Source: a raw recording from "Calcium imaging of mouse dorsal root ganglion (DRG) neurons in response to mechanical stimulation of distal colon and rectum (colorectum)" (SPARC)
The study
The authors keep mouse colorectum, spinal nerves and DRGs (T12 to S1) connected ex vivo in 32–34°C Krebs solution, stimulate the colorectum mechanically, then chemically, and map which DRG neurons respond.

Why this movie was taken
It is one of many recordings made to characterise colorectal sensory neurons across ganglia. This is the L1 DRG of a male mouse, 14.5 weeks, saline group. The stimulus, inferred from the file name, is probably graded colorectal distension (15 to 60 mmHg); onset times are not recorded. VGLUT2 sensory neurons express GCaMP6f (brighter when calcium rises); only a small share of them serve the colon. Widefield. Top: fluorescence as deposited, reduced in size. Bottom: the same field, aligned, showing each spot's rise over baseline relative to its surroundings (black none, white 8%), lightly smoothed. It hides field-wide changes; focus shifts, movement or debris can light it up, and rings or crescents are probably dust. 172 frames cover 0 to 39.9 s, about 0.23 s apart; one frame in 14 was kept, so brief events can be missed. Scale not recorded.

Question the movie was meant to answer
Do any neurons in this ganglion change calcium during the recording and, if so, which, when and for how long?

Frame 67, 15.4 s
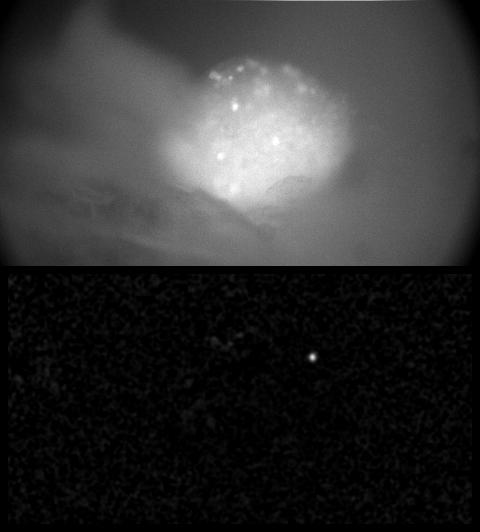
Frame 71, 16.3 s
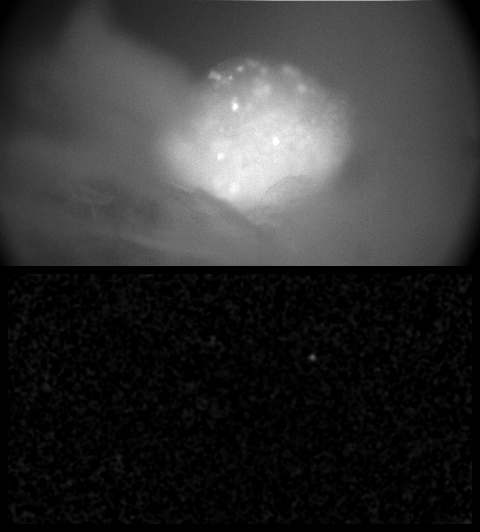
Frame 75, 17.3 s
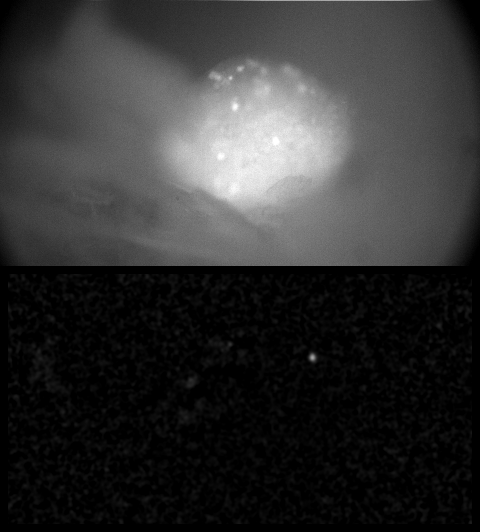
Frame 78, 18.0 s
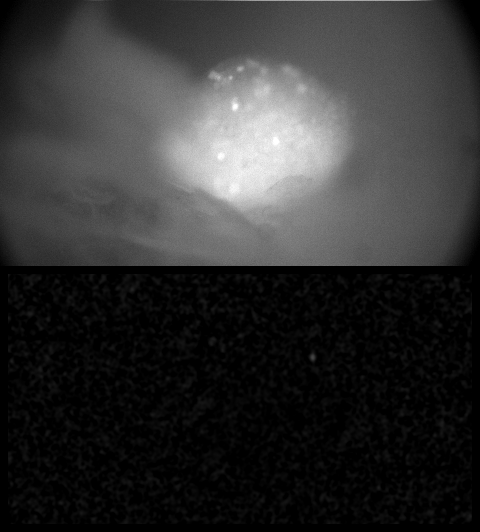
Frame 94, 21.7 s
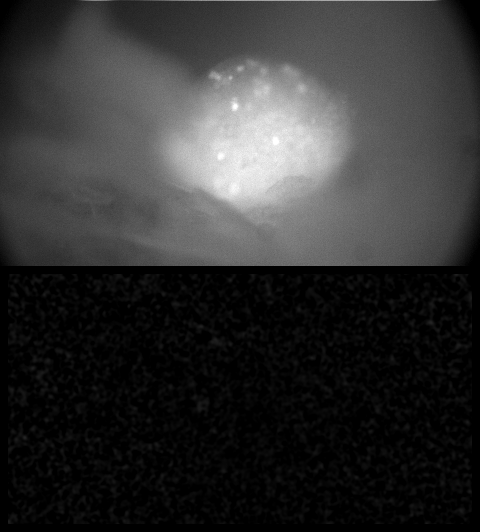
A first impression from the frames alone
Marginal neuron's calcium changes line up with several movement events. Frames show its main fall at 15.4-16.3 s during the displacement near 15.6 s, a rebound to about 10% at 17.0 s with the jolt, and a small rise at 23.8 s with the next jolt, while the bright soma beside it stays level. Inference: the ending is driven by the same mechanical event that tugs the nerve, perhaps pressure release followed by re-application. It would be partial mechanical locking on top of ongoing firing, because rises at 18.4, 20.3, 20.8, 22.9 and 27.3 s have no matching jolt and the 9.1 s and 28.7 s events have no clear effect. Direct traction on the ganglion or nerve could also excite the cell.

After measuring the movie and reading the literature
Neuron's flickers not shown to follow tissue jolts
A small nerve cell at the edge of a mouse sensory ganglion really brightens and dims while the tissue is nudged, probably by pressure steps in the bowel, but most tests over this one 40-second recording find its flickers no closer to the nudges than chance, so the nudges are not shown to drive it.

Not tested first: there is no pressure log, repeat trial, nerve block or full-rate data, so what drives this neuron cannot be settled here. This concerns one cell in one 40-second recording.

A small neuron at the upper right edge of the L1 ganglion starts bright, loses most of its signal at about 15-16.3 s, rebounds at 17.0 s and then gives a few small transients until about 31 s. These changes are real: six transients have the shape of the soma rather than a displaced image, neighbours stay level and alignment makes no difference.

The claim is that they follow tissue jolts. Four of seven late transients peak inside a motion episode, against 1.7-1.9 expected (p=0.02 or 0.056 depending on the start time), but for the whole movie it is 6 of 14 (p=0.11). Correlations are null (p at least 0.30), onsets are not closer to composite motion than shifted times (p=0.14-0.19), the nearest-jolt distance in the active period is 0.83 vs 0.90 s (p=0.43) and there is no average rise after a jolt. Against my reading, two motion traces gave p=0.019-0.040 among 30 uncorrected variants, and the nearest-jolt test over wider windows gave 0.011 and 0.030. A later index that detects strong step-locking elsewhere gives r=0.17, p=0.20. Power is 47% if half of the events are locked, so the result is "not shown", rather than "excluded".

The jolts themselves fit four steps of about five seconds every 6.5 s (p=0.002-0.015 over 3,000 shuffles), as in the paper's 5-s distension steps. I infer that they are pressure edges, with a template chosen after seeing the data. Against that clock, the cell is brightest before the first step and declines through all four. Its seven late transients are no nearer to edges than chance (1.07 vs 1.09 s, p=0.53), although the 17.0 s event starts within a frame of a jolt.

Other movies do not repeat it. My first comparison failed its positive control and is withdrawn. The replacement finds locking in all six spots of one movie with large focus steps, probably motion, and only 2 of 24 spots elsewhere. The same soma is silent in the shear recording.

The nearest paper opened is PMC7991386: distension is known to move the ganglion and to evoke signals. Ongoing activity is known (PMC11017743), and movement-driven firing is known in injured ganglia (PMC12140901). Nothing new is established. Keeping one frame in 14 could hide or mimic coincidence within 0.23 s.

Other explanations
(a) Colorectal afferent partly driven by pressure steps on top of ongoing activity: about 25%. For: rises +6.7 counts at inferred step 3 and +1.75 at step 2; 4/7 peaks in motion episodes, p=0.02. Against: +0.04 and +0.98 at steps 1 and 4; on-edge p=0.14, off-edge p=0.97; no graded response; highest before the first inferred step.
(b) Pressure release caused the 15-16 s fall: about 10%. For: within about 0.5 s of the end of inferred step 2. Against: one event; no similar fall at the end of step 1; fitted break at or before the motion.
(c) Traction on nerve or ganglion excites the cell: about 4%. For: the nerve-xy and ganglion-xy p values, 17.0 and 23.8 s overlap. Against: largest jolt (23.3 s) followed by a small rise, 28.5-28.9 s jolt by none; most tests null.
(d) Motion, focus or processing makes the brightness changes: about 1%. Against: raw soma-shaped changes, level neighbours. It does happen elsewhere: the upper-left cluster (66,213) follows the jolts (r=0.38, p=0.006; traces).

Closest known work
Nearest: PMC7991386 (opened). Same preparation; distension moves the ganglion and evokes calcium signals. What differs: no test of transients against motion in the passages read. What is left as new: nothing established.
PMC6513768 (passages): same 5-s distension steps, L5-S1; responders classed by pressure, no motion locking in passages read.
PMC12140901 (passages): vessel movement or poking evokes clustered firing through Piezo2 in nerve-injured DRG; vasoconstrictor-evoked clusters not seen in normal DRG. Same: movement at the ganglion as a trigger. Differs: injury, clusters, vessels.
PMC11017743 (passages): spontaneous DRG calcium activity stopped by lidocaine on the nerve. Same: ongoing activity. Differs: in vivo, inflamed paw.
PMC3995067 and PMC6288476: search hits, not opened.

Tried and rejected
Motion or focus artefact in this soma; saturation (none near it). Correlation, onset, peak, nearest-jolt and jolt-triggered tests: mostly null, exceptions listed. First cross-movie metric: failed its positive control, replaced. Pressure clock as a general tool: fit scores 0.76 (20201009 S1), 0.54 (20200917 L5), 0.37 (20180525 L1) and 0.31 (shear), so it is not generally usable; time bases of the others were assumed to be 40 s. Spot (149,210) active at 5-15 s, dipping near 8.9 s, silent in steps 3-4: does not validate the clock. 

Data handling: one frame in 14 was kept and frames were reduced, so brief jolts or spikes and exact order within 0.23 s are lost; this could hide locking or create coincidence. About 22% of frames after 16 s lie within 0.25 s of a jolt peak. The bottom panel's smoothing spreads times, so soma and motion were measured in the top panel; the panel was used only for other spots.

